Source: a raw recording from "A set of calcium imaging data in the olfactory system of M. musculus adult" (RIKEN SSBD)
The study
Two-photon GCaMP imaging in living adult mice, covering sensory neuron cell bodies in the epithelium, their axon terminals in olfactory bulb glomeruli, and mitral/tufted cell dendrites and cell bodies. The collection was made to compare activity during nasal airflow (natural breathing, artificial sniffing or continuous flow) and during odors at several dilutions.

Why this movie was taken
It is one trial of many, not chosen for what it shows, and may be uneventful. It films olfactory bulb glomeruli (mitral/tufted dendrites, inferred; GCaMP variant not recorded). Odor: benzaldehyde 1:2000 (inferred from a file label). Artificial sniffing, one cycle per 0.6 s (inferred). Stimulus times are not recorded; onset at about 43 s is inferred from sampled trials of this series, and the end is unknown. Both panels show the same 509 x 24 µm strip. Top: gray fluorescence, lightly smoothed. Bottom: dF/F against the 36-41 s mean, 4 µm blur: black no change, red +30%, yellow +80%, white +150% or more, blue -25%, cyan -50%. 264 frames, 0.106 s apart, each the mean of 3 scans, cover 36.0-63.9 s of a 70 s recording. No motion or bleaching correction; detector offset not subtracted, so slow drifts or shifts may not be neural.

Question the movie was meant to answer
Does fluorescence along the strip change during the odor trial, and if so where, when, in which direction, and with any relation to the sniff cycle?

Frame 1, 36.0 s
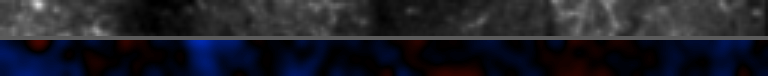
The strip most likely crosses several olfactory bulb glomeruli, where mitral and tufted cells spread their apical dendritic tufts and sensory axons expressing the same odorant receptor converge on them. Glutamate from those axons, shaped by periglomerular inhibition and dendrite-to-dendrite excitation, depolarises the tufts; calcium enters and GCaMP brightens. The brighter, finely filamentous patches fit dendritic tufts, while the dim gaps between them are probably glomerular borders, blood vessels or unlabelled neuropil.

Airflow alone can drive this circuit, since in other work many sensory neurons respond to mechanical stimulation, so artificial sniffing every 0.6 s may already impose a rhythm on the tufts. Benzaldehyde, expected near 43 s, will test whether odor excites particular glomeruli, suppresses others through local inhibition, or alters that rhythm.

For now the dendrites are at pre-odor baseline, with no glomerulus strongly active: calcium signal lies close to the 36–41 s mean, with small patches slightly above it and broader ones slightly below. The deepest dip sits beside a dim gap, next to filamentous neuropil. It could be a low phase of the sniff cycle, but a single frame cannot separate that from noise or slight tissue movement, and dim regions exaggerate fractional changes.

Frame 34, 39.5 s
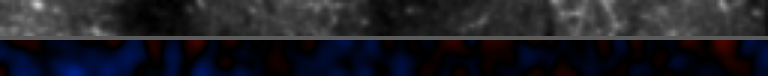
Airflow alone already drives some of these mitral and tufted dendrites. Calcium in the tufts before the first dim gap rises and falls about every 0.6 s, swinging roughly ±6% around its mean, and the tufts at the opposite end pulse by about ±5%, peaking some 0.07 s later. This matches the artificial sniff period. The tufts between the two dim gaps follow more weakly, by about ±2%. In other work sensory neurons and bulb output neurons lock to sniffing without odor, partly because the receptor neurons sense moving air (PMC7378796).

The tufts between the second dim gap and the filamentous patch show no such rhythm, nor do the bright filaments themselves. Tissue moving with the airflow should disturb that sharp structure most, so the pulses are probably neural: glomeruli that differ in airflow sensitivity or in local inhibition. No glomerulus shows a sustained rise, and the dip noted beside the dim gap comes and goes, as expected of noise in dim neuropil.

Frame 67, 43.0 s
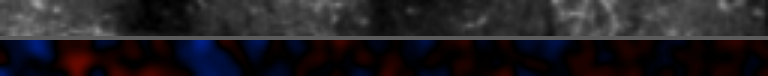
The mitral and tufted dendrites keep pulsing with the sniff and show no clear odor response by 43.0 s. The tufts before the first dim gap swing from troughs of about −5 to −10% to peaks of about +2 to +7%, near 39.9, 40.5, 41.1, 41.6, 42.3 and 42.8 s. Views a little more or less than one cycle apart therefore catch them high or low in turn. The steady size of these pulses suggests that each inhalation delivers a similar mechanical drive.

The tufts beyond the filamentous patch pulse slightly later, and their shared brightening at 42.4 s is probably one such cycle rather than a separate burst. The first tufts past the first dim gap sink by about 5–8% from 41.8 s. That dip precedes the inferred odor onset, so odor-evoked inhibition is unlikely. The zone between the second gap and the filamentous patch stays flat: airflow barely drives it. Benzaldehyde must still reach the mucus and drive the receptor neurons, so its silence does not yet mean insensitivity.

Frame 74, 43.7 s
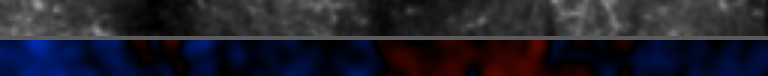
The sniff rhythm continues and no strong odor response has appeared, but the quiet zone between the second dim gap and the filamentous patch begins to stir. The tufts before the first dim gap are low at 43.2 s, high at 43.4 s and low again by 43.7 s, one ordinary 0.6 s airflow cycle, and those at the opposite end follow more weakly.

The quiet zone rises by only 2–3% around 43.1–43.3 s, mainly on the side next to the filamentous patch, then reaches about +5% at 43.7 s. It carried no sniff rhythm before, so this is not a neighbour pulsing in opposite phase. A first trace of benzaldehyde from the preceding inhalation could excite it faintly, with the next inhalation bringing more. The changes are small, though slightly larger than any this zone has made so far, and two faint rises cannot establish odor sensitivity.

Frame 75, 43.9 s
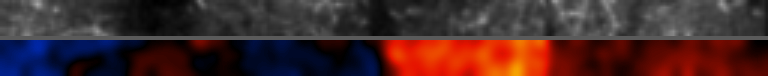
One glomerulus now responds strongly, most likely to benzaldehyde. Between 43.7 and 43.9 s, the mitral and tufted tufts between the second dim gap and the filamentous patch jump from about +5% to roughly +30–50%, highest near the filamentous patch, and their raw fluorescence brightens too. The active zone is about 105 µm wide, large but plausible for one glomerulus, since the median effective diameter in young adult mice is about 78 µm (PMC12686850). It ends sharply on both sides, where a focus shift would hardly respect those borders.

The tufts rise almost together across that width, as expected if converging axons of one receptor type release glutamate in a synchronous volley and dendritic excitation spreads it through the glomerulus. Tufts in and beyond the filamentous patch rise only weakly, by about 10%, from weaker or slightly later input, while those before the first gap remain in the low phase of their airflow rhythm, without clear new inhibition. The slight elevation one sniff earlier may already have been the start of this response.

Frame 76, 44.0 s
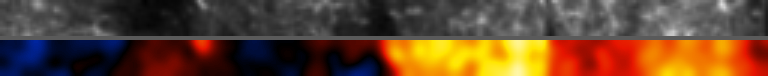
Benzaldehyde probably now drives a second group of mitral and tufted tufts, about 0.06 s behind the first glomerulus at half rise. That glomerulus keeps climbing, from roughly +30–50% to +60–100%, still stopping sharply at its borders. Over the same step, tufts in the filamentous patch reach about +20–35% and those beyond it about +45–65%, from roughly +10% at 43.9 s.

The neuropil beyond the patch brightens more than the patch itself, although it lies farther from the first glomerulus. This argues against out-of-focus light and points to separate input. The later rise could reflect receptors less sensitive to benzaldehyde or slower recruitment of mitral cells; in other work, glomeruli receive their inhalation-linked glutamate at a spread of latencies (PMC8059884). The step between patch and neuropil beyond may mark another glomerular border.

Tufts before the second dim gap stay near baseline, apart from one small spot, so excitation is selective. Those before the first gap are slightly below their mean, as they were just before the odor.

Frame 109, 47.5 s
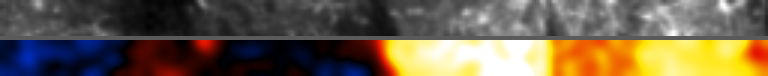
Benzaldehyde recruits several glomeruli, and each inhalation drives them afresh. The first glomerulus climbs in two steps, to about +100% at 44.2 s and, with the next sniff, to about +160% at 44.6 s. It then swings between roughly +110% and +150–160% every 0.6 s, as calcium partly decays before the next axonal volley. The tufts beyond the filamentous patch do the same, from peaks near +150% at 44.7 s to about +130% by 47.0 s, with troughs near +90–100%. The patch peaks near +105% and sags to about +60%, perhaps through receptor adaptation or presynaptic inhibition of the axons. The first glomerulus peaks about 0.1 s earlier in the cycle than the airflow-driven tufts before the first gap.

Tufts between the two dim gaps rise briefly to about +30–50% at 44.4 s, halve within about 0.4 s and are near baseline by about 46–47 s; weak input may have fired them before periglomerular inhibition caught up. A small spot beside the first gap fades more slowly. The tufts before that gap miss one airflow peak, reaching only −4% at 44.2 s, recover for three sniffs, then sink by several percent. Brief and then slower inhibition would fit but is not proven.

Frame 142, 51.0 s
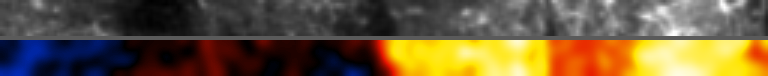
The first glomerulus is now losing drive while the tufts beyond the filamentous patch regain theirs, reversing their earlier courses. Averaged over each sniff, the first falls from about +135% to +100%, sagging across nearly its whole width, whereas the far tufts edge up from about +115% to almost +130%; the patch between them slips to about +50%. Odor ending would probably lower them all, so glomerulus-specific causes fit better: perhaps stronger receptor adaptation, or presynaptic inhibition of the most active axons. In other work, successive inhalations facilitate the glutamate input of some glomeruli and depress that of others (PMC8059884).

Both regions still pulse with every 0.6 s sniff, by about ±13% and ±17%, so axonal volleys continue even as their mean effect changes. The tufts before the first gap keep their smaller airflow rhythm but around a lower level, about −7%, with troughs to −14%. Their preserved pulses show that air still drives them, and the steady shift makes lateral inhibition plausible, though slow drift is not excluded. Tufts between the gaps remain close to baseline, and the small spot flickers, then fades.

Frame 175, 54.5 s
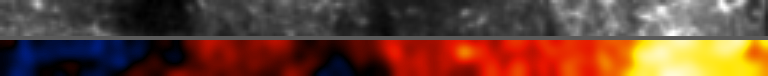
The first glomerulus loses its drive steadily while the tufts beyond the filamentous patch keep theirs. Each sniff still lifts calcium in the first glomerulus, but successive peaks shrink, from about +105% at 51.1 s to +87% at 52.2 s, +64% at 53.5 s and +52% at 54.0 s. The low values at 53.3 s and 54.5 s, about +47% and +28%, are troughs between volleys rather than sudden collapses. One small bright structure, perhaps a thick dendrite or small cell body, fades more slowly.

The far tufts swing between about +105% and +140% throughout, and the patch holds near +45%, so benzaldehyde is still arriving at full rhythm. Adaptation of the first glomerulus's receptor neurons, or presynaptic inhibition of its axons, explains this better than odor ending; in other work habituation of glomerular responses to prolonged odor arises mostly in the receptor neurons (PMC4585128).

The tufts between the gaps rise modestly from about 53.0 s, to about +10–17% beside the first gap, and stay up, perhaps released from inhibition as their neighbour weakens. The tufts before the first gap stay low on average as the first glomerulus declines, which argues against it being the main source of their dip.

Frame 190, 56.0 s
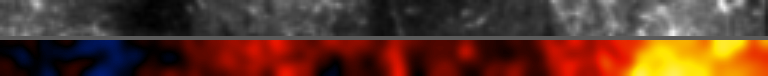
Benzaldehyde delivery probably stops near 55.6 s. The tufts beyond the filamentous patch pulse as before through peaks of about +138% at 54.9 s and +135% at 55.4 s. The next peak, due near 56.0 s, fails to come, and their calcium instead falls to about +73%. The patch declines at the same moment. Airflow has not stopped, because the tufts before the first gap still peak on schedule near 55.9 s. The far tufts therefore seem to lose their odor-driven volleys, although odor may remain in the mucus.

The first glomerulus was already fading before this break. It pulses to about +42% at 54.7 s and +34% at 55.3 s, then drops to about +10% by 56.0 s. These shrinking volleys fit adaptation during the odor, followed by its end. A thin process just past the second gap stays near +27% as its surroundings fade, perhaps a dendrite with separate input.

The tufts before the first gap briefly return almost to their baseline swing, peaking near +2% at 55.4 s, and the tufts between the gaps keep a modest rise that grows on the side toward the second gap.

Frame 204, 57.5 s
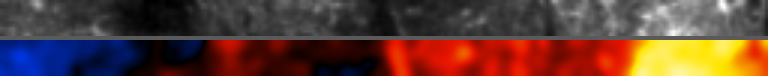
The far tufts rebound without their sniff pulses, so the recovery looks unlike renewed odor volleys. Their calcium climbs from about +71% at 56.3 s to +93% by 57.2 s and then levels off, with sniff-locked swings of at most about ±2%, against ±16% during the earlier plateau. Lingering odor that excites the most sensitive receptors almost continuously could do this, as could relief from presynaptic inhibition or prolonged dendritic activity. Nothing in the frames separates these.

The first glomerulus behaves differently: it recovers from about +10% to peaks of +22 to +27% at 56.4, 57.0 and 57.5 s, still in step with the sniff. Some odor therefore probably remains in the inhaled air or mucus. The patch dips near 56.8 s and only partly returns.

The tufts before the first gap move the opposite way, sinking to a mean near −12% with troughs of −17%, while their airflow pulses continue. Peaks there at 56.6 and 57.2 s fall near troughs in the first glomerulus, so the two now run almost in opposite phase. A strip-wide drift would not split them like this; lateral inhibition or weaker axonal drive could.

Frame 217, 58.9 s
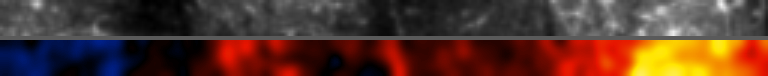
The far tufts and the first glomerulus both lose drive, so the rebound was brief. The far tufts decline gradually from about +93% to +81% by 58.3 s and +70% by 58.6 s, then pause until 58.9 s. The first glomerulus still pulses with each sniff, but its peaks shrink from about +27% at 57.5 s to +21% at 58.1 s and +15% at 58.7 s. Both fit residual benzaldehyde clearing from the mucus. The thin process past the second gap stays near +25%, which again suggests that it has its own input.

The tufts between the gaps brighten near 58.4–58.6 s, to about +20% beside the first gap, and rise again at 58.9 s. These pulses come about one sniff apart, so airflow-driven input may be gaining strength there as inhibition relaxes; irregular local input could also do this.

The tufts before the first gap keep pulsing between about −5% and −16%. They do not recover as the far tufts weaken, so those are unlikely to be their main inhibitory source.

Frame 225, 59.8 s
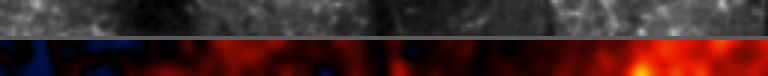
The far tufts lose more of their benzaldehyde drive: calcium falls from about +60–80% at 58.9 s to +45–55% by 59.3 s and +20–40% by 59.8 s. Small sniff-spaced shoulders of about ±3% ride on this fall, as if weak axonal volleys still briefly renew calcium, although far less than during the odor plateau. The patch falls to about +10–20% and the first glomerulus nears baseline, while its thin process fades more slowly. A small spot at the far tufts' near edge stays highest, perhaps a dendrite or cell body clearing calcium slowly.

The tufts between the gaps fire their strongest pulse since odor onset, reaching about +30% beside the first gap at 59.0 s before falling to about +13% by 59.5 s. It coincides with the airflow peak of their neighbours before the gap, so a sniff probably triggered it, perhaps after local disinhibition.

The tufts before the first gap peak near −6% at 59.0 s, fall to −17% at 59.3 s, then return to baseline at 59.7 s. The higher second peak hints that their suppression is easing, but one cycle cannot show recovery.

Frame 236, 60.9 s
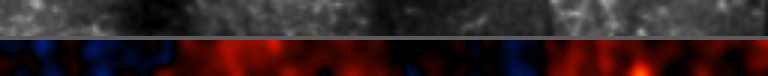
The far tufts lose nearly all their remaining calcium elevation, with only slight sniff modulation. Their calcium falls from about +28% at 60.0 s to +12% at 60.4 s, pauses near +14% until 60.7 s, then drops to about +5% by 60.9 s. The pause comes one sniff after the previous shoulder, so a weak volley probably still renews calcium; indicator decay alone would be smooth. The small spot remains highest, near +40–50%, fitting a structure that clears calcium slowly. The filamentous patch keeps about +10–20%, while the first glomerulus hovers around baseline.

The tufts before the first gap continue their airflow rhythm, low at 60.0 and 60.5 s and near baseline at 60.2 and 60.8 s. The far tufts' weak shoulders lead those peaks by about 0.15 s, a quarter of a cycle rather than opposite phase, so the two need not inhibit each other. Their troughs still reach −14% once the far tufts are weak, making inhibition from there an unlikely explanation of their dip. The tufts between the gaps pulse too, reaching about +15–20% beside the first gap at 60.9 s.

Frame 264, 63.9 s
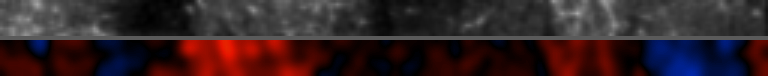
The benzaldehyde response ends here, and the far tufts fall below where they started: calcium goes from about +5% to −2% by 61.6 s, then to about −10% from 63 s onward, reaching −17% at the core. Photobleaching across the strip would not leave the filamentous patch near +10%, so reduced axonal release or post-odor inhibition is plausible. Their airflow rhythm is also nearly gone, about ±1% against ±5% before the odor, which fits receptor neurons left adapted. The small spot among them declines smoothly, from about +30% at 61.4 s to nothing by 63.0 s, supporting slow calcium clearance.

The first glomerulus stays close to baseline but now pulses weakly with each sniff, by about ±2%, which it did not do before the odor. A residue of benzaldehyde, or lasting potentiation of airflow-driven input, could explain this.

The tufts between the gaps pulse at the sniff rate between about +8% and +20% beside the first gap, perhaps through disinhibition. Those before it swing from about −12% to near or slightly above baseline each cycle, almost the original airflow rhythm around a slightly lower mean, rather than showing lasting inhibition.

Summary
In a glomerulus, olfactory axons sharing one odorant receptor release glutamate onto mitral and tufted dendrites; local interneurons limit that drive, and GCaMP reports the resulting dendritic calcium. Before the odor, airflow alone made calcium pulse every 0.6 s, by about ±6% in tufts before the first dim gap and ±5% in the far tufts, but not measurably in the first glomerulus. At 43.9 s that probable glomerulus, between the second gap and the filamentous patch, jumped to +30–50%, and the patch and far tufts followed about 0.06–0.1 s later. Tufts between the gaps rose only briefly, near 44.4 s. The first glomerulus peaked near +160%, pulsing with each sniff, and declined from roughly 48.5 s to about +28% by 54.5 s. The far tufts kept pulsing around +115–130% until 55.6 s, lost that rhythm, rebounded smoothly to +93% and reached about +5% by 60.9 s and −10% from 63 s. Tufts before the first gap kept their airflow rhythm around a lower mean. Benzaldehyde therefore probably recruited neighbouring glomeruli with different time courses, shaped by receptor sensitivity, adaptation, inhibition and odor clearance, which this movie cannot separate.

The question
Largely answered. Fluorescence rises strongly from 43.9 s in the first glomerulus, then in the patch and far tufts, and fades sooner in the first glomerulus. The sniff relation is clear in period: pulses 0.60 s apart run before, during and after the odor, growing to about ±13% and ±17% in the two strongest regions. Movement is an unlikely cause, since sniff-locked displacement is only about 0.1 µm and regions with sharp structure stay flat before odor. Phase relative to inhalation is unknown because sniff times are unrecorded. In a companion trial of the same strip, more airflow without a named odor excited the far tufts and those before the first gap but barely the first glomerulus, so the latter's response is best attributed to benzaldehyde, while the far tufts also respond to air. Odor onset and the end near 55.6 s remain inferred. The decrease before the first gap is modest, a mean of about −7% deepening to −12% near 57–58 s; inhibition and slow drift are not separated.

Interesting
First, the two strongest regions separate during the response: the first glomerulus fades over many sniffs while the far tufts keep pulsing until 55.6 s. This is convincing in this trial. Stronger receptor adaptation or presynaptic inhibition in one, or higher-affinity receptors in the other, could cause it; in other work adaptation is often visible already in the glutamate input (PMC8059884). Imaging axon terminals and dendrites together across concentrations, with GABA-B receptors blocked, would help.

Second, the far tufts abruptly lose their sniff rhythm at 55.6 s, then rebound smoothly and finish below baseline with their airflow pulses nearly gone, while neighbours keep pulsing. Odor ending and leaving adapted receptor neurons could explain the loss; the rebound is harder to explain. The companion airflow trial also ended below baseline there, so the undershoot is not specific to benzaldehyde. Recorded valve and sniff times, with glutamate imaging, would test this.

Third, the first glomerulus carries a faint sniff rhythm after the odor, about ±2%, that it lacked before, while tufts between the gaps respond briefly near 44.4 s and later pulse more strongly, up to about +30% at 59.0 s. Residual odor and local disinhibition are possible. The rhythms are clear here, their causes are not; repeated odor and clean-air trials, then local GABA-A block, would test them.

